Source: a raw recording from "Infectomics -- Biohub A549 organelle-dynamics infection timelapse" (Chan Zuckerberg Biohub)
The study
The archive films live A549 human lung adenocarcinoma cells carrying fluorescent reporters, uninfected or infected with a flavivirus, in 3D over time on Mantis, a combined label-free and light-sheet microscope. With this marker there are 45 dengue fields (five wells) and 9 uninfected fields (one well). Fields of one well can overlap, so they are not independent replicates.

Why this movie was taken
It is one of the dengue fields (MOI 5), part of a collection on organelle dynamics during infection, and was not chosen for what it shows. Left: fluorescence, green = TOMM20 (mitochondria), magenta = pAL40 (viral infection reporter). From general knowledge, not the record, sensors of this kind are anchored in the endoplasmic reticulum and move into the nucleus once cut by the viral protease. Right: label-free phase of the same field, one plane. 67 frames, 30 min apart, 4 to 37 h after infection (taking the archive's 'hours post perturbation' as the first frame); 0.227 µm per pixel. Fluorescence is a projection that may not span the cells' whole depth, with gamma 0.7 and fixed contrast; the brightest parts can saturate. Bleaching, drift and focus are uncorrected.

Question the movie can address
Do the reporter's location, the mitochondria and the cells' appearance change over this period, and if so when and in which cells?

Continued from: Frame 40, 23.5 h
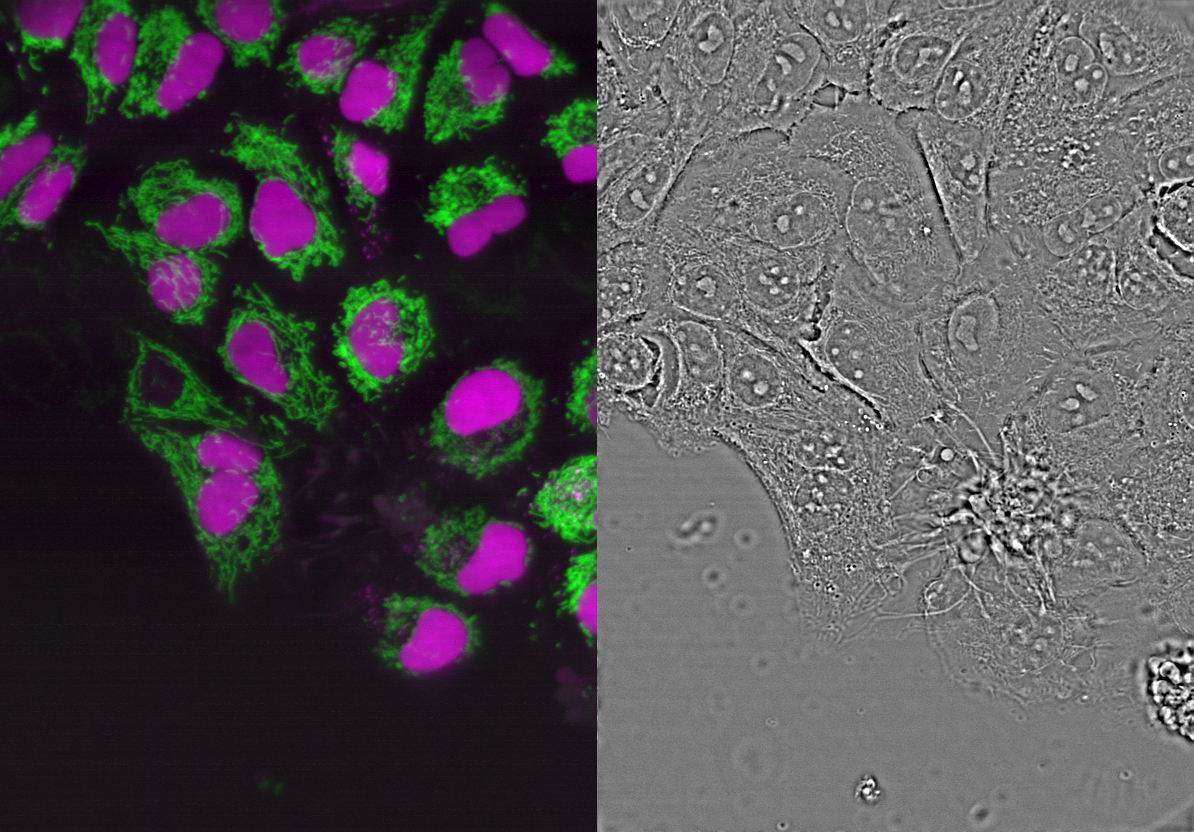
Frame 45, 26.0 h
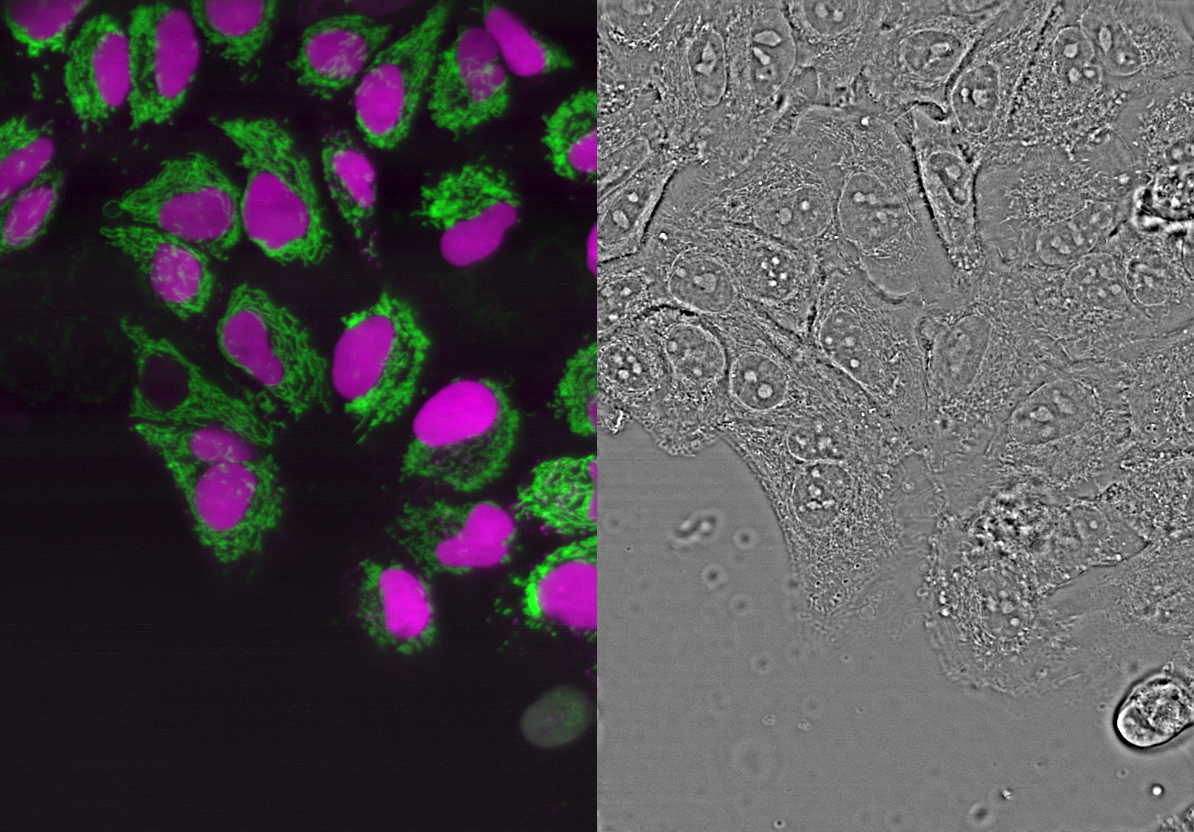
No cell completes a division in this interval; survivors crawl and close in around the dead. The droplet-containing cell's corpse keeps its retraction fibres through 24.5 h, then shrinks by 25.0 h to a compact clump. By 26.0 h the neighbouring bright daughters have spread around or beneath it. They may be engulfing debris, but nothing visibly enters them.

A round cell at the upper right margin becomes a blebbing mass by 25.0 h and does not recover, so it is probably a third death. It carries little visible reporter, so death again does not track pAL40 brightness. Where the tapered cell's bubbling corpse lay, a smooth round body with dim, diffuse fluorescence appears at 25.5 h; it could be a detached cell drifting in or the remnant itself. The vacuoles in the left-edge cells are nearly gone by 24.5 h, so vacuolation can reverse within hours.

Above the first corpse, one cell's mitochondria slide off its nucleus to one side as the nucleus lengthens, fitting migration. The right-edge cell's mitochondria, punctate at 23.5 h, look filamentous by 26.0 h. Mitochondria therefore show no field-wide collapse, and the pAL40-poor nucleus stays dark.

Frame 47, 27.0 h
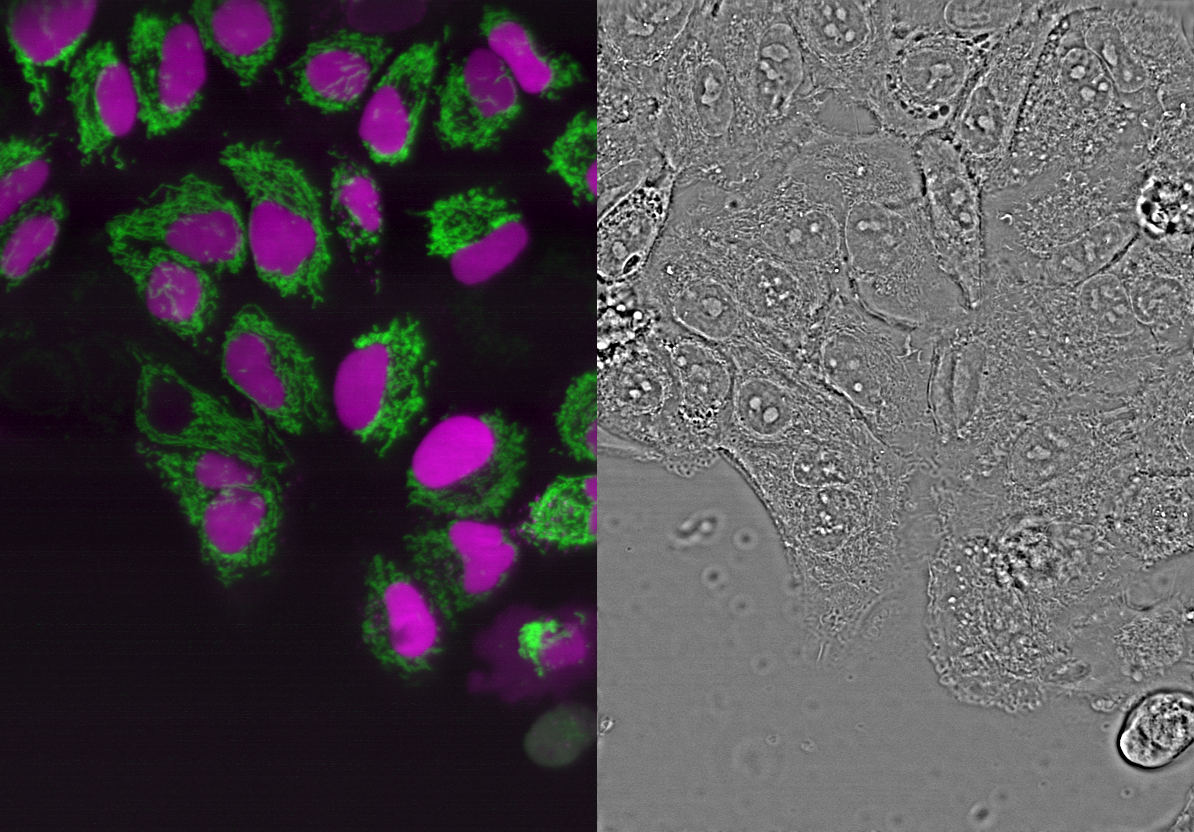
Vacuolation returns, in reporter-bearing cells as well as unlabelled ones. By 27.0 h the labelled cell above the left-edge corpse narrows and fills with round, phase-dark, thin-walled compartments while its pAL40 stays nuclear and its mitochondria persist. A smaller cluster forms in a nearly unlabelled cell below that corpse, and a row of beads appears around an upper labelled cell. Intact nuclei and retained reporter argue that these cells are stressed rather than dying. The corpse itself, a nearly unlabelled left-edge cell that becomes a blebbing mass by 26.5 h, is probably the cell that had vacuolated at 20–22.5 h.

The bright cell at the right edge, just above the smooth floating body, apparently passes through mitosis. At 26.0 h its pAL40 is nuclear; by 26.5 h it has rounded on retraction fibres, with pAL40 dispersed and little mitochondrial signal visible. By 27.0 h it is flat again, with pAL40 across its thin margins and a compact TOMM20 cluster beside a probable re-forming nucleus. Rapid respreading favours mitotic exit over collapse. Only one daughter is identifiable; its sister is probably out of view. Survivors retain mainly filamentous mitochondria, and the pAL40-poor nucleus stays dark.

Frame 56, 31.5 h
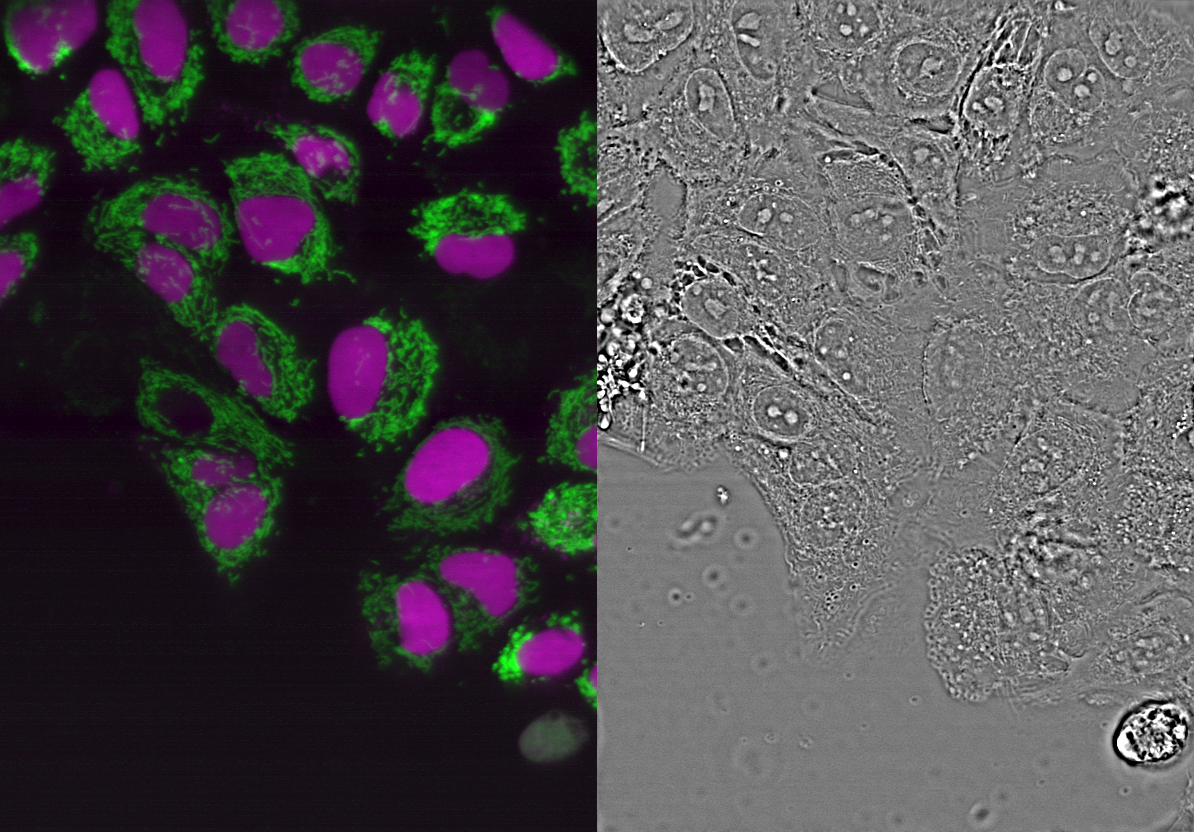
Vacuolation spreads and then reverses in most affected cells. The labelled left-edge cell stays full of phase-dark compartments through 29.0 h, then respreads by 31.5 h with pAL40 still nuclear. A nearly unlabelled cell near the left-edge corpse and an upper labelled cell are ringed by them through 29.0 h and flatten again; some at cell margins may be retraction gaps. In an adjoining upper cell a round body presses into or over the nucleus at 29.5–30.5 h, leaving a matching hole in its pAL40, then disappears by 31.5 h. Another nearly unlabelled cell vacuolates from 31.0 h. Such compartments multiply in two other dengue fields over these hours but not in three uninfected fields, so infection-related stress is likely; their membrane source is unknown.

The right-edge cell did exit mitosis: its diffuse pAL40 is back in one nucleus by 28.0 h. Elsewhere nuclear pAL40 falls by roughly a tenth to a quarter, while cytoplasmic reporter in uninfected cells holds nearly steady, so turnover outpacing synthesis fits better than bleaching.

Mitochondria remain filamentous, but in an upper-right cell they ring a clear juxtanuclear zone from about 27.5 h. The floating body never spreads and turns coarsely granular, favouring a dead cell. The pAL40-poor nucleus stays dark.

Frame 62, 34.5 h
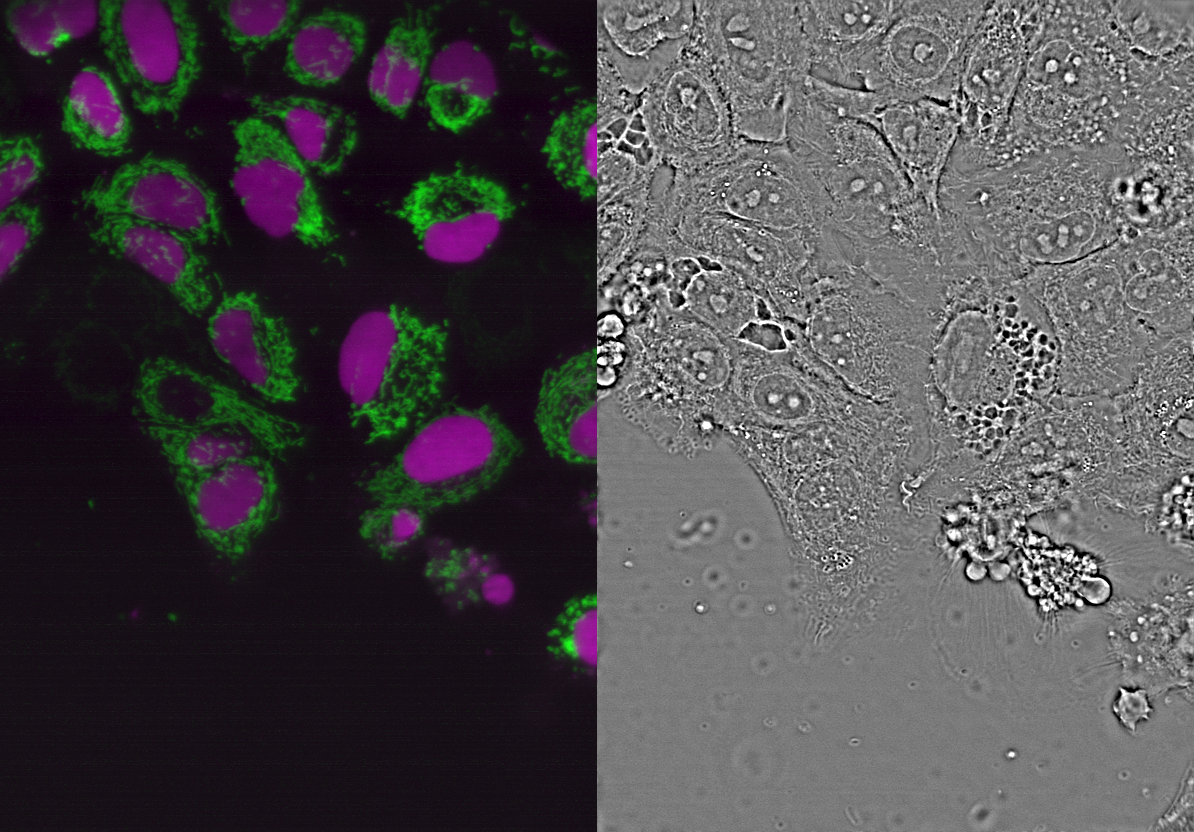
Death now takes the sister pair beside the first corpse, almost together. At 33.5 h both still have large, bright nuclei; by 34.0 h the right sister is a blebbing mass with dim, scattered TOMM20 and no nuclear pAL40, while the left nucleus narrows. By 34.5 h the left has collapsed too, and reporter remains only in compact bodies or blebs. Dying within about half an hour of each other, 14 h after birth, suggests a shared inherited state, possibly infection load, though damage from the neighbour is possible. A right-edge cell without clear nuclear pAL40 also loses its TOMM20 by 34.0 h, with blebbing there by 34.5 h, so it probably dies too.

Vacuolation reaches its most extensive form yet. The bright cell above the pair fills with compartments from about 33.0 h, its mitochondria loosening into an open mesh beside an intact, reporter-filled nucleus, and another cluster enlarges at the upper left edge from 32.5 h. Swollen endosomes or dilated ER could be responsible. Unlike the earlier episodes, these do not reverse by 34.5 h. Most other survivors keep filamentous mitochondria; the pAL40-poor nucleus stays dark.

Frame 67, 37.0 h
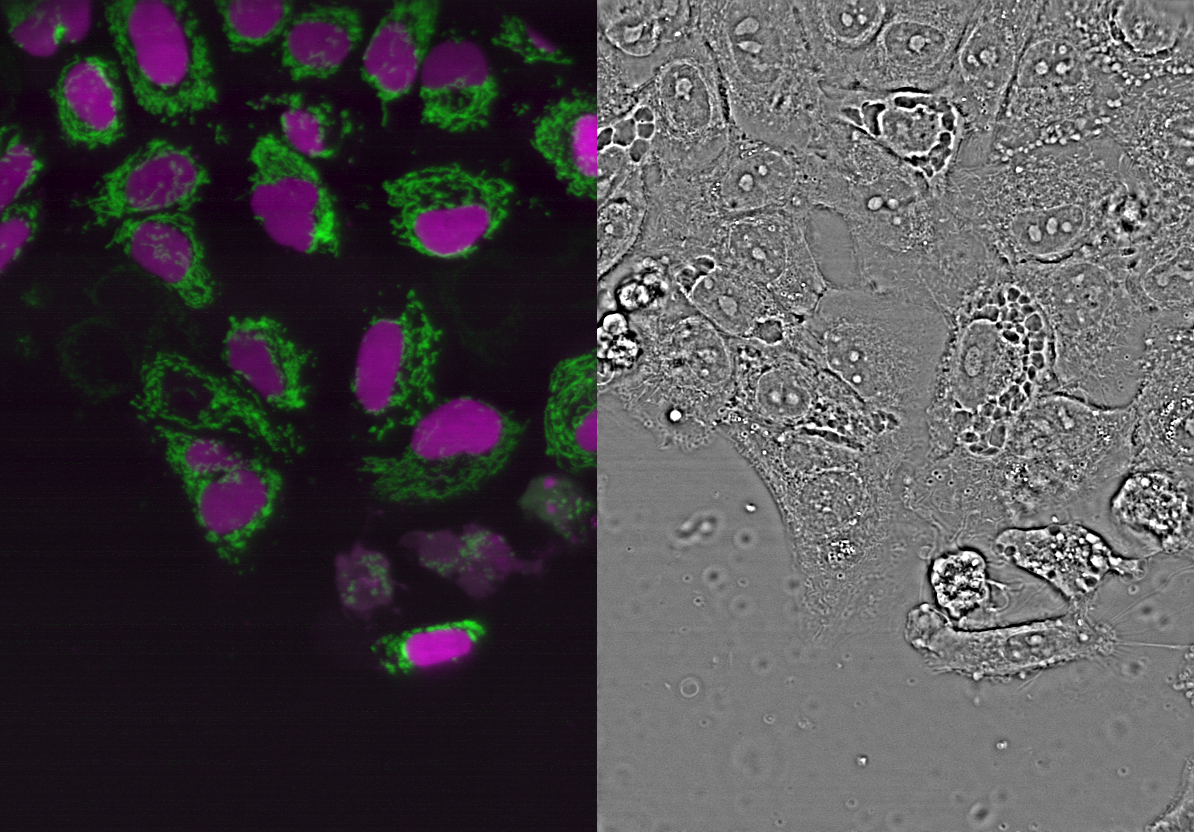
Vacuolation, which has come and gone since about 20 h, is now widespread and lasting as the film ends. In the bright cell above the dead sisters, compartments enlarge and enclose more of an intact nucleus. From about 35.5 h they also ring the nucleus of a small upper cell, and by 36.5 h the pAL40-poor cell has small ones near its margin, so this stress does not require nuclear reporter. Dilated ER or swollen endosomes could cause it.

Mitochondria shorten in these cells. TOMM20 breaks into short rods in the bright vacuolated cell, in the small upper cell and, without any nuclear reporter, in the pAL40-poor cell. Impaired fusion is one candidate: dengue protease cleaves mitofusins in A549 cells [PMC4696832]. General stress is another.

The sisters do not recover: concentrated pAL40 disperses by 35.5 h. A bright cell crawls in from the right edge, contracts at 36.5 h and respreads beneath them, reporter still nuclear.

Overall, nuclear pAL40 rose mostly from 8 to 18 h, then in most survivors fell by half or more from its peak; deaths began near 22 h. Nuclei in uninfected fields stay dark throughout, so the rise reports infection; its link to each death remains unproven.

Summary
PAL40 is probably held at the ER until dengue NS2B-NS3 frees it to enter the nucleus. At 4 h it was mainly cytoplasmic, over dim nuclei. Nuclear signal began climbing at about 7 h in the undivided droplet-containing cell, at 8–10 h in many others, and at about 15 h in laggards such as the central pair, which nearly tripled by 18 h. Uninfected fields filmed identically kept dark nuclei to 37 h, through division. The cells kept cycling: each mitosis dispersed nuclear pAL40 and broke mitochondria into short pieces, and within about an hour the daughters usually rebuilt filaments and re-imported reporter. Division clustered at 4.5–13 h. From about 20 h cells filled with phase-dark vacuoles, often reversibly at first, lastingly from 33 h. From 22 h scattered cells contracted, blebbed and lost their fluorescence, beginning with the droplet-containing cell; two bright sisters followed at 34–34.5 h. Nuclear pAL40 in most survivors later fell by half or more, without a matching loss in uninfected cells, so turnover outpacing synthesis fits better than bleaching.

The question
Largely yes. The reporter clearly changes location: nuclei are dim at 4.0 h, many bright by 11.0 h, and laggards join by 18 h. Undivided cells brighten too, and uninfected nuclei do not, so infection rather than mitosis or baseline cleavage explains the rise. No tracked nucleus saturates, so the plateau after about 13 h in the earliest cell is real. Mitochondria change mainly with division, migration and death; from about 35 h TOMM20 also shortens in several cells, including vacuolated ones. Appearance changes from 20 h, in individual cells: vacuoles, corpses at 23.5 h, dead sisters at 37.0 h. Vacuoles multiply in the two other dengue fields checked but little in three uninfected fields, so they probably belong to infection; deaths are less specific, because a few blebbing bodies occur in uninfected fields. All uninfected fields come from one well, and nothing here reports virus in cells lacking pAL40.

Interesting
1. Sisters died within about half an hour of each other, 14 h after birth. They may have inherited a shared viral load or death-protein state, though damage from a neighbour is possible. The timing is clear, the cause a guess from one pair. Test: compare death intervals of sisters with those of equally close unrelated cells, in infected and uninfected fields, with a caspase reporter and a membrane-permeability dye.

2. Vacuolation comes in episodes. Cells at the left and upper edges filled with vacuoles and recovered within a few hours, two were probably dead within hours of an episode, and later ones persisted. Nearly unlabelled and pAL40-poor cells took part; they may be infected but unable to report, or responding to infected neighbours. Dilated ER, swollen endosomes or macropinosomes could supply the membrane. Test: ER and endolysosomal markers with viral RNA or NS3 staining, following single cells through an episode.

3. Nuclear notches form beside mitochondrial caps within 1.5 h of birth, and one partly reversed. Crowding or the centrosome seems likelier than viral membranes, with moderate confidence. Test: centrosome and double-stranded RNA labels, with microtubule disruption.

